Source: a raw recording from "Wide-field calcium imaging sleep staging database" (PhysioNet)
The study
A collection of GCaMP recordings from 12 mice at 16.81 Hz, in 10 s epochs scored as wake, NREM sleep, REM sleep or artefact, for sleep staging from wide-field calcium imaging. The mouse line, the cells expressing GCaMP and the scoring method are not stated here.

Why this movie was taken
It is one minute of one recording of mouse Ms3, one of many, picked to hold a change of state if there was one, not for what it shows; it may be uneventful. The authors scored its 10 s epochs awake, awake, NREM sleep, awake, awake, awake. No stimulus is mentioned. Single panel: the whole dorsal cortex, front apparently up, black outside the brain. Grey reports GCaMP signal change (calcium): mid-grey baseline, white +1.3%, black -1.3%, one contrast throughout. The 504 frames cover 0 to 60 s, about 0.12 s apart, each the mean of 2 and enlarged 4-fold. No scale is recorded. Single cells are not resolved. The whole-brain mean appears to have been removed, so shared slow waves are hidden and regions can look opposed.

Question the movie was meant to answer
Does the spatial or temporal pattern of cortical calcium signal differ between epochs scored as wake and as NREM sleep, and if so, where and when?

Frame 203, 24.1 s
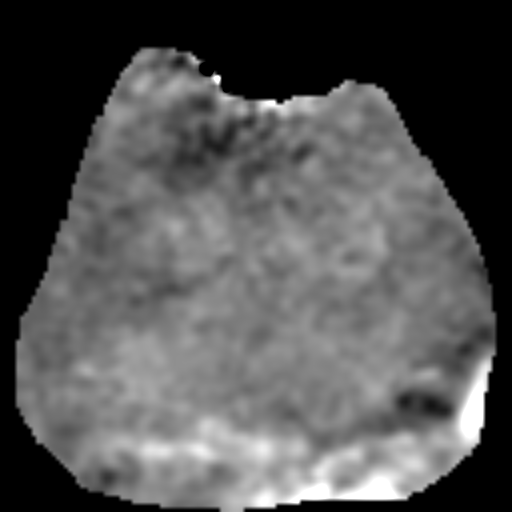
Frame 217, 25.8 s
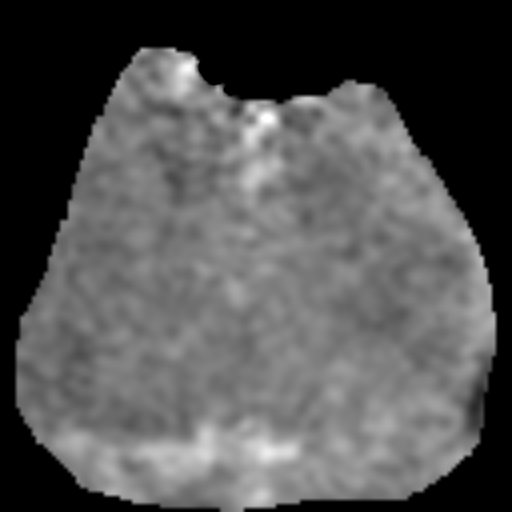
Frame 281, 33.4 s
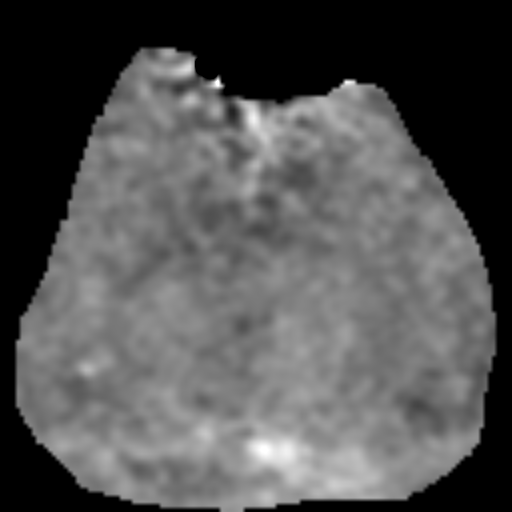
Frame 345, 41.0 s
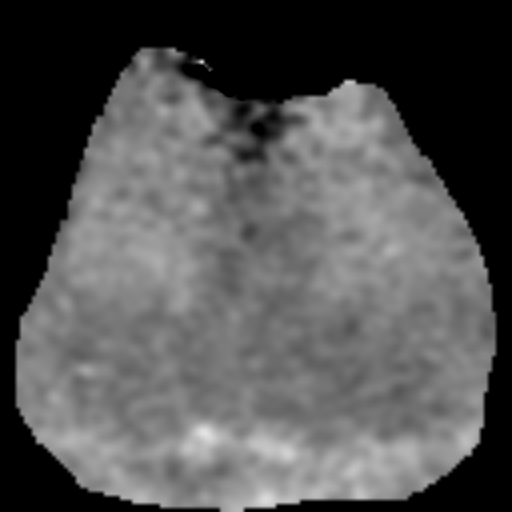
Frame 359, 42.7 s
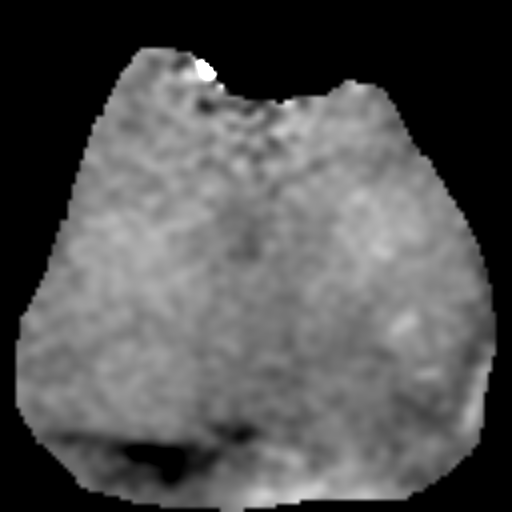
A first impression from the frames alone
Repeated paired posterior activation with frontal cortex low, after the scored return to wake. The frames show posterior cortex rising on both sides in several pulses from 33.0 to 35.2 s, up to about 0.6% in one hemisphere and 0.35% in the other, while frontal cortex falls to about -0.3%. At 34.1 s the rise forms two lobes beside a low midline strip. The usual waking opposition is frontal high and posterior low, so this is its strongest reversal in the minute. It falls in an epoch scored awake, with no edge flare. Other mesoscale imaging links an occipital-high, sensorimotor-low pattern to NREM and drowsy waking (PMC9653484). Drowsiness outlasting the scored epoch is inference; visual input, or a quiet-waking rhythm, could also drive it.

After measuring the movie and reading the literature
Back-of-cortex pulses just after a sleep epoch
Once, three seconds after an epoch scored as sleep, the back of both halves of a mouse's cortex pulsed up for about two seconds while the front dipped, in a pattern that the same mouse shows more strongly in sleep and that is already published, but whether drowsiness caused it could not be tested.

The cause could not be tested: there is no EEG, EMG, pupil, unprocessed or calcium-insensitive signal here, and several measurements went against a sleep-related reading.

What is seen is one event. Three seconds after an epoch scored as NREM, posterior cortex brightened on both sides in five irregular pulses, about two per second, while frontal cortex darkened. The strongest, at 33.6 s, reached +0.53% left and +0.31% right, with frontal cortex near -0.37%. The posterior-minus-frontal index peaked at 0.80%, against 0.28% elsewhere in the minute. Edges were calm and no frames repeated. The midline strip was equally dark before, so it is not part of the event. Removal of the whole-field mean could produce roughly 0.07-0.12% of the frontal dip, but not local posterior pulses. Averaging to 8.4 frames per second could alias a faster rhythm.

The same mouse shows a similar map in REM (r = 0.78) and in two NREM transients (r = 0.80, 0.79), at two to three times the amplitude. In its wake epochs a strong match occurred in four of seven bordering sleep and none of seven others. That is suggestive only: Fisher p = 0.07, and two of the four were simply carried over from the preceding sleep epoch, leaving two of seven new rises, this event included. A wake epoch without a visible sleep neighbour held more counted pulses than this one, with a different map. The map was absent in the all-awake Ms11 but appeared in Ms5 during wake and not during its NREM epoch, with approximate alignment. The axis is also the largest component in all four movies of Ms3, windows elsewhere in this minute match the REM map, and this minute's own NREM epoch stays at or below 0.29%. Resemblance therefore does not diagnose sleepiness.

I put lingering drowsiness or blurred ten-second scoring at about one half, an ordinary quiet-wake fluctuation or visual rhythm at about one third, and visual input at a tenth.

The pattern itself is in print. Wang and colleagues (PMC9653484) describe an occipital-high, sensorimotor-low pattern that dominates REM, comes and goes in NREM, is seen in wake only when drowsy, and is more frequent before microarousals, with events near one second and delta-band power. The first reader's link to NREM should read chiefly REM. The dataset record reports nothing comparable and its paper was not found. What is left as new is one pulsed run with a flat midline, at one of four visible NREM-to-wake changes in this mouse: too little to claim.

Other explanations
1. Ordinary quiet-wake fluctuation or visual-system rhythm along the dominant axis, not sleep-related: about 35%. For: PC1 in every Ms3 movie; Ms5 wake epochs match; wake pulses in fc11 epoch 6. Against: largest index of the minute by 6.5 sd; absent from the 5 Ms3 wake epochs of fc1 and fc3 not bordering sleep and from all 6 Ms11 epochs. Published 5 Hz V1-retrosplenial bouts (PMC12894671) lie above this movie's 4.2 Hz limit, so an aliased faster rhythm is possible and untested.
2. Visual input or eye movement: about 10%; no stimulus recorded, no eye data, not testable.
3. Mean-removal artefact: could supply part of the frontal dip (about 0.07-0.12%) but not the localised bilateral posterior pulses; under 3% as the whole account.
4. Motion, haemodynamics or aliased heartbeat: under 3%. Edges calm, pulses transient, fast and not vessel-shaped. Vessel outlines appear in the larger slow maps of Ms3, so part of the REM and NREM resemblance may be haemodynamic.

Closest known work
PMC9653484 (opened, checks, text only), the nearest. Same: bilateral occipital-high, sensorimotor-low calcium pattern; dominant in REM (REM-like:opponent 23:1), transient in NREM (1:1.1), rarer in wake (1:3.2), where similarity was confined to drowsy states (their Supplementary Fig. 15, not viewed); more REM-like states before microarousals and more opponent states during them; component events of about 0.92 s with delta-band power. Differs: retrosplenial cortex is its most active region, while here the midline strip is flat; it uses EEG, EMG and pupil over many events. It calls the pattern chiefly REM-like, not NREM as the first reader wrote. Left as new: only the run of about five pulses after one scored NREM epoch, one event.
PMC12894671 (opened): 5 Hz V1-retrosplenial voltage bouts in awake mice; similar regions, faster, no sleep link.
PMC11116703 (opened): retrosplenial components prevail in deeper anaesthesia; a different state.
PMC7142160 and PMC9876570 (not opened; abstracts): retrosplenial activity around hippocampal ripples; leads only.

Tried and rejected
Motion or edge flare (no relation). Repeated frames (none). A true midline decrease (rejected). A stable 2 Hz line (spectra broad). REM-map specificity by local windows (failed). 1-4 Hz patterned amplitude as a sleep marker (failed; bursts as large or larger in all-awake Ms11). Pulse count as a state marker (failed; 3-8 per wake epoch after REM in fc11, 0-5 in NREM epochs). Propagation (none at 0.12 s). Independence of the four sleep-adjacent cases (failed for two). Transfer to Ms5 (map in wake, not NREM).

